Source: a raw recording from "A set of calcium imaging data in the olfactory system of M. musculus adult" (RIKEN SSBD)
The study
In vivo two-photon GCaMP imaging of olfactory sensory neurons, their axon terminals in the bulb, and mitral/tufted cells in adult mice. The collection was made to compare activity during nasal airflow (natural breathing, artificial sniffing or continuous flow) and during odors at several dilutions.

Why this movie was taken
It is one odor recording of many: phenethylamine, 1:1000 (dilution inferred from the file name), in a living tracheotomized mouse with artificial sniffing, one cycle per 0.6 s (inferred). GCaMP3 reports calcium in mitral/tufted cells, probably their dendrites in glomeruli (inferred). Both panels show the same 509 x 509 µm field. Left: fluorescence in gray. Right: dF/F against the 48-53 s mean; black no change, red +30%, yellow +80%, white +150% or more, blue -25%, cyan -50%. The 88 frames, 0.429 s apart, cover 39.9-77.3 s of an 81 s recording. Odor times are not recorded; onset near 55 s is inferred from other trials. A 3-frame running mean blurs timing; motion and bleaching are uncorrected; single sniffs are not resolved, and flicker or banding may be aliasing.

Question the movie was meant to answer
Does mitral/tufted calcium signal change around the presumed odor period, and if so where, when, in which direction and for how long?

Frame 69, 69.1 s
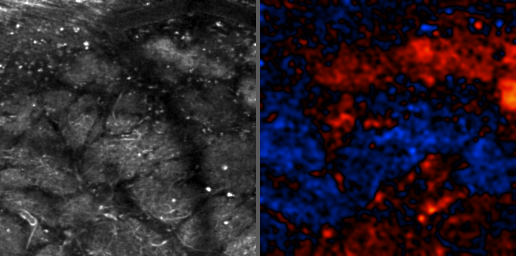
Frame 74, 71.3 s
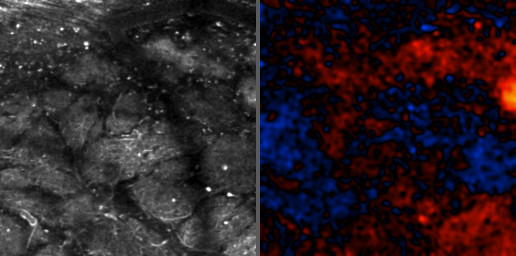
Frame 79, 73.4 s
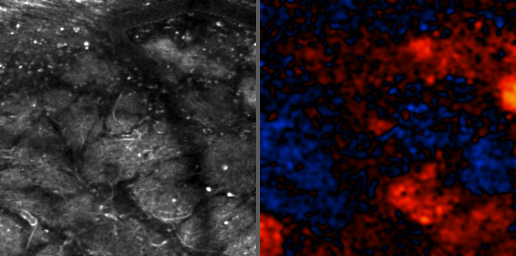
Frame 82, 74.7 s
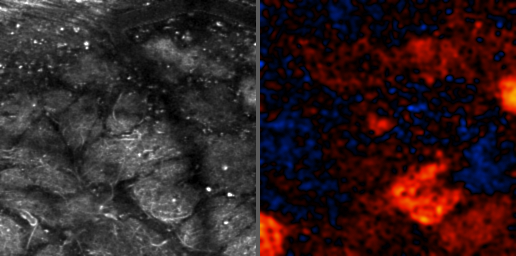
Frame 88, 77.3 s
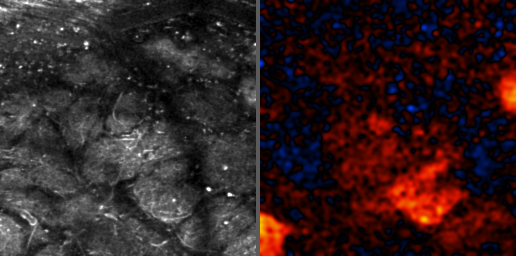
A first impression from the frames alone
Delayed second wave about 6 s after the presumed offset. Seen: after excitation has nearly cleared, the oval glomerulus rises again from about 8% at 72.6 s to near 30%, the strand-crossed base returns to about 17%, and the opposite-corner glomerulus climbs from about 10% to 50-55%. Tissue between them stays near reference. The oval and strand-crossed glomeruli were the two strongest odor responders, so a trace return of odor seen only by the most sensitive receptors fits them. The opposite corner was not excited in the odor period here, and my notes say it was suppressed in two other trials, so trace odor alone does not explain it. Inference: either a second chemical event, such as valve flushing or desorption from mucosa, combined with release of suppression, or network rebound with a fixed delay. The similar timing in three trials makes chance unlikely.

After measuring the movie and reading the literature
Smell-map spots light up again after odor
In three of three recordings from one field in a mouse's smell center, about three to five seconds after a 12-second smell response ended, the most strongly driven spot, part of a second one and a third that was dim or silenced during the smell slowly brightened again, for a reason these recordings cannot show.

The cause of this wave could not be tested: there is no odor sensor trace, blank, lower concentration or varied duration. What follows separates the wave, which is seen, from its cause, which is inferred.

During the presumed odor (about 55.1-67.6 s) mitral/tufted signal rises in many glomeruli and falls in a few. Most excited areas return toward baseline within 2-3 s of offset. Then, in 3 of 3 trials of one field, three places brighten slowly. The oval glomerulus, among the strongest responders (about +120%), falls to +3-6% near 70.5 s and climbs to +30-33%. The base of the strand-crossed glomerulus reaches +22-30%. The opposite-corner glomerulus, at -4 to -14% in odor, reaches +22-41%. Late-wave maps correlate at about 0.95 between trials, against at most 0.10 for pre-stimulus changes. Drift is at most 0.25 px and the rise survives registration. Three-frame averaging blurs timing but cannot make a 5-s local rise; the excerpt hides how the wave ends. The claimed 6 s delay is when the rise is obvious; fitted starts are 2.9-4.9 s after half-offset.

The wave is selective: 2 of 9 odor-excited regions rise by more than 0.1 in every trial.

I favor lingering or slowly returning odor, at a little under even odds. Phenethylamine has a sensitive receptor with strongly driven dorsal glomeruli, and an amine was recovered after an olfactometer pulse elsewhere. The first reader argued that the corner is not excited by odor. In 2 of 3 trials it brightens for the first few frames, before the tissue beside it, then goes flat or negative, as a glomerulus excited by weak and suppressed by strong odor would. Trial 5 does not show this lead.

Several results go against that reading. Seven of nine excited regions hardly return, including strongly driven ones. The silent gap needs adaptation or inhibition. The late pattern resembles the plateau at least as much as the onset. Starts do not establish one shared trigger: oval and corner agree, but the base and the threshold crossings do not.

A bulbar echo is therefore possible. Simple rebound is weakened: the corner's late rise does not grow with its suppression (n = 3), and the most suppressed area recovers at offset without a late wave. A sharp second pulse is unlikely, since the late rise is 8-16 times slower than onset; a gradual leak is not excluded.

The nearest paper opened, PMC13066794, reports inverted post-odor patterns in which ON glomeruli are suppressed. Left as new is delayed re-excitation of an ON glomerulus after a gap, in one field, with the source and afterimage papers unread.

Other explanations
1. Delayed bulbar re-excitation without odor (recovery from post-odor inhibition, network afteractivity, centrifugal input), about 0.3. For: reproducible (3 of 3 trials), slow, selective; corner flat or suppressed in odor. Against: corner late rise does not grow with suppression (odor -0.04/-0.11/-0.14; rise 0.44/0.45/0.35; n = 3); the most suppressed area, the bottom-right corner, returns promptly and has no late wave (late +0.03/+0.04/+0.07); the oval was excited, not suppressed.
2. Discrete second odor pulse from a valve or flush, about 0.15. For: similar time in 3 of 3 trials. Against: maximum late slope in the oval is 8-16 times lower than at onset (0.10-0.15 v 1.1-1.6 per s), though a weak or gradual leak would be slow too. No valve record exists.
3. Spontaneous or sniff-alias fluctuation, under 0.03: pre-stimulus 6-s changes at most 0.032 in the three ROIs; late maps repeat at r about 0.95. Ripple on the traces may be aliasing.
4. Motion, focus, bleaching or display artefact, under 0.03: shifts at most 0.25 px, wave persists after registration. Axial drift is not excluded directly, but sharpness is nearly stable. The 3-frame mean (1.3 s) can shift starts by about 0.4 s but cannot create a 5-s local rise; unsubtracted offset alters percentages only; the clip ends at 77.3 of 81 s, so the peak and end of the wave are unseen (inference).

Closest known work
Nearest opened: PMC13066794, mitral/tufted glomeruli in mouse. Same: structured post-odor activity lasting seconds. Differs: OFF patterns are anticorrelated with ON and ON units are suppressed; here the strongest ON glomerulus is re-excited after a gap. That gap and slow return, in one field, is what is left as new.
PMC3578271 (opened): OFF responses (2% of glomerular regions) and rebound in some inhibited neurons, checked with varied durations. Differs: at or soon after offset; no delayed second wave in the passages read.
PMC4219419 (opened): occasional mitral off-responses and slow dynamics; no second wave in the passage read.
PMC8059884 (opened): glutamate signals that return slowly after offset; no silent gap then rise in the passages read.
PMC3610170 (opened): offset responses in awake mice from sniff bursts; unlikely with artificial sniffing (inference).
PMC9352350 (opened): phenylethylamine, a preferred TAAR4 ligand, strongly activates paired dorsal glomeruli; no delayed wave in the passages read.
PMC3715246 (opened): trimethylamine and other odorants partly recovered after the pulse; no neural data.
PMC8127944 (opened): counts 1 s after a plume to include rebound.
PMC5890244, PMC8474650, PMC4585128 (opened): no relevant passage matched.
PMC3761593 (Patterson 2013, odor afterimage; not available): the most important unread lead.

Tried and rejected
Motion: at most 0.25 px, wave kept after registration. Focus: small sharpness change. Duplicate trials: no shared frame noise. Repeated frames: none. Spontaneous drift: pre-stimulus null far smaller. Corner rebound proportional to suppression: opposite trend if any, n = 3. Late pattern as a copy of the onset pattern: did not separate weak from strong odor, and within the oval favored plateau. Shared trigger from co-varying starts: fitted starts of two places agree, but the base and the 0.1 crossings do not support it, so it is no longer used as support. Corner leading the oval at onset in trial 6: not used, because its rows are scanned later in the frame (inference); only the adjacent ring was compared. Two last searches failed because the limit was reached.

